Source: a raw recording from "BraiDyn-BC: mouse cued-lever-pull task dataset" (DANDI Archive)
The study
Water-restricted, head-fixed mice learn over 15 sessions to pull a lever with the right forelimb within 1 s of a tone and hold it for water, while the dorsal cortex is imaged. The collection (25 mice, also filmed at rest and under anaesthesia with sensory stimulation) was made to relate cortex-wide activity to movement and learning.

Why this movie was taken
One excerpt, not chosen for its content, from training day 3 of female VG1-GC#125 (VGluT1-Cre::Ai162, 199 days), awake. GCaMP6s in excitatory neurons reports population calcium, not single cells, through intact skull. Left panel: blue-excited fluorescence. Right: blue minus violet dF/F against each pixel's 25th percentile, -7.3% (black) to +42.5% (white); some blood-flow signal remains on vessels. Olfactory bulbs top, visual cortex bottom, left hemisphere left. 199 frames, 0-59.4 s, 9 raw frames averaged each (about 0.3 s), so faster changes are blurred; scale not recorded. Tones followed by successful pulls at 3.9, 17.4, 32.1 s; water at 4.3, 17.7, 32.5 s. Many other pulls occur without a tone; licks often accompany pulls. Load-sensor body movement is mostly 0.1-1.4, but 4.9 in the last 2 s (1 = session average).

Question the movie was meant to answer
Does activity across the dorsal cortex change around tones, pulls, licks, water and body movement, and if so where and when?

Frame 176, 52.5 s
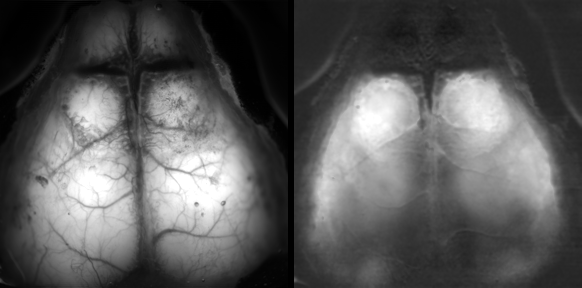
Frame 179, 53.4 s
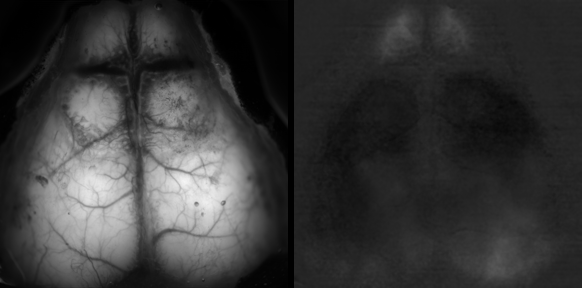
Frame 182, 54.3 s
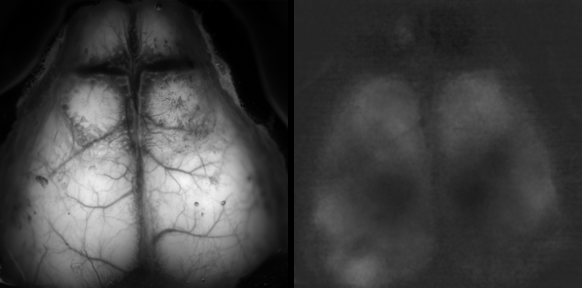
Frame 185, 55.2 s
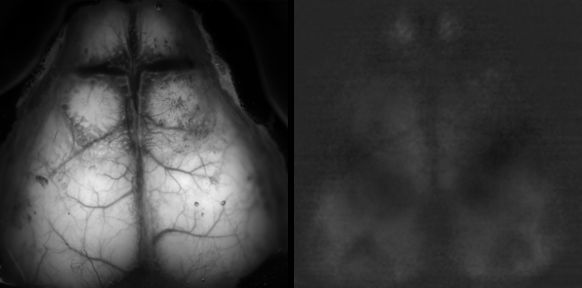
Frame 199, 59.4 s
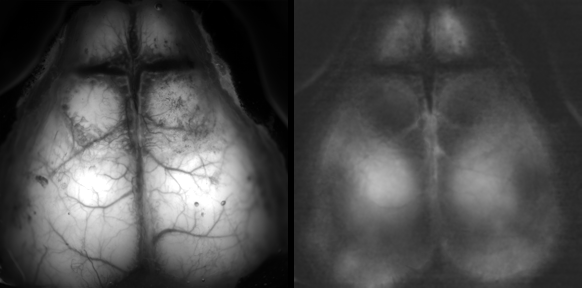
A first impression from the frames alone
Strong body movement holds the parietal patches up while anterolateral frontal cortex stays low. Frames: from 57.6 to 59.4 s both patches dominate and plateau, left brightest at the end, with frontal cortex low until a slight late rise. Sensor comparison already in the notes: 2 s averages of patch signal follow body load (r about 0.8), frontal signal hardly does. Inference: the patches carry trunk or limb movement or posture, and frontal bursts mark something briefer, such as pull or lick initiation. A lever bout and licking overlap, so pulling and body movement are not fully separated.

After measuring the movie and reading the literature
Limb-body cortex stays active through whole-body movement
In six of six recordings from four head-fixed mice, paired patches of cortex that probably sense the limbs and trunk were more active when the body moved more, while a frontal area followed body movement less; this largely matches earlier reports and does not show which body part, or what cause, is involved.

What could not be tested comes first. No hindlimb or trunk video, atlas overlay, frame-rate load, violet-only images or GFP mice were available, so body part and cause remain inferred. One result goes against the reading: in the day 6 recording, lever time predicts the patches better than load.

In the last two seconds load reaches 4.9 times the session average. Two symmetrical patches brighten from about 7% to 19-27% dF/F and stay up, while lateral frontal cortex remains at 1-4% until a slight late rise. Frontal cortex is at its usual level, not shut down; visual cortex and olfactory bulb rise too. The clip ends mid-bout, and averaging nine frames hides faster modulation.

Patch signal follows load in six of six excerpts from four mice (r 0.72-0.88), and in the main movie stays at 0.8 without the final bin. Patches exceed their clip mean in 34 of 40 high-load bins. Frontal cortex follows load less in all six, but the difference beats every circular shift in only four, one barely. Load outweighs lever and lick in five of six regressions. With little lever use, three of six load rises lift the patches clearly, all in the resting mouse, and in one of these frontal cortex rose relatively more.

Duration differs between the areas. Late in 19 of 20 long lever bouts the patches exceed frontal cortex, and frontal cortex falls in 18; the patches rise in only 15. Frontal cortex carries the same indicator, so decay or averaging alone cannot make the difference. Raw blue fluorescence shows the relation and in-plane shift is below 0.1 px, so subtraction and registration are unlikely sources; blood flow and focus are not excluded.

The relation is not exclusive to the patches. Forelimb cortex and olfactory bulb often follow load, and in two mice much of the cortex does. Patches rank in the top 2-8% of cortical pixels. By landmarks they are best read as limb and trunk somatosensory cortex, about 70% likely.

The other half of the idea, that frontal bursts mark pull or lick initiation, is not supported as a rule: on day 8, 17 of 21 bursts had neither.

The nearest paper, PMC7332290, already reports hindlimb cortex correlating with leg movement and anterolateral motor cortex with tongue movement. PMC10120783 reports S1 most active in steady walking after a broad onset response, and the source paper a brief-versus-lasting contrast after pulls. What remains is a load-cell description in six excerpts. The finding is real and repeats, but is largely expected.

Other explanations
1. Pull or right-forelimb effort. About 20% as main cause. For: load and pull correlate (r 0.56-0.91); pull wins on day 6; a forelimb-S1 position also follows load (r 0.59, 0.77, 0.84, 0.28, 0.80, 0.62). Against: load survives in 5 of 6 regressions and in low-lever bins.
2. Arousal or a broad movement state. About 10% as main cause, probably a contributor. For: the relation is not confined to the patches. Olfactory bulb r 0.56, 0.75, 0.81, 0.12, 0.83, 0.32; in #78 and the resting mouse retrosplenial, lateral or medial frontal sites reach 0.57-0.83 in most cases. After removing the whole-cortex mean the patch r is 0.65, 0.78, 0.31, 0.65, 0.18, 0.48: focal in about four of six movies. Against: the patch is in the top 2-8% of cortical pixels in 6 of 6; in #129 visual, retrosplenial and M2 sites fall with load.
3. Blood flow, focus change or movement artefact. About 5%. Against: present in raw blue fluorescence, focal, in-plane shift at most 0.06 px. Not excluded: violet alone, focus, GFP.
4. Indicator decay or averaging makes the plateau. Under 5%. Frontal cortex, same indicator and averaging, falls in 18 of 20 long bouts; faster modulation is invisible.
5. Posterior parietal association cortex. About 5%; by landmark the site is too far forward, but no atlas was overlaid.

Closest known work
NEAREST: PMC7332290 (opened), 13 mice, home-cage wide-field GCaMP6. Hindlimb cortex correlates with hindlimb/leg video movement and ALM with tongue movement. Same: limb-body area follows body movement, frontal area something else. Differs: lick task, trial averages, video not load cell, no long bouts.
PMC10120783 (opened): broad cortical activation at locomotion start diminishes in steady walking, when S1 nodes show the largest activation over rest. Closest to sustained S1 against transient activity; locomotion.
PMC10986998 (opened): forelimb and hindlimb somatosensory areas contribute most to decoding movement from rest.
PMC9671502 (opened): somatosensory limb cortex generally most informative about upcoming self-initiated pulls; before movement.
PMC12307678 (opened): source paper, MOs brief, other somatosensory areas slightly lasting.
PMC10731520, PMC7179949 (opened): no direct match in passages read.
LEFT AS NEW: only the load-cell numbers in this lever task and their spread over six excerpts.

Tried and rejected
Rejected: dependence of the patch-load correlation on the last bin (0.80, 0.81 without it); lever time as full explanation (holds only on day 6); choice of ROI (transferred ROIs agree); in-plane motion, repeated frames, clipping and subtraction; frontal suppression; frontal bursts as reliable pull/lick markers; a one-bin lag (worse in 6 of 6). 
Failed or weak for my reading: patch-frontal difference not beyond all shifts in 2 of 6; patches rose in only 15 of 20 long bouts; 3 of 6 low-lever load rises clear, all in one mouse; global-mean removal leaves r 0.31 and 0.18 in two movies. 
Limits: 30 autocorrelated bins per movie, two shift tests limited to 27-29 shifts, six one-minute excerpts, three of them from one mouse. Main-movie patch ROIs were chosen from frames 193-199, so that bin is not independent; the value without it is.

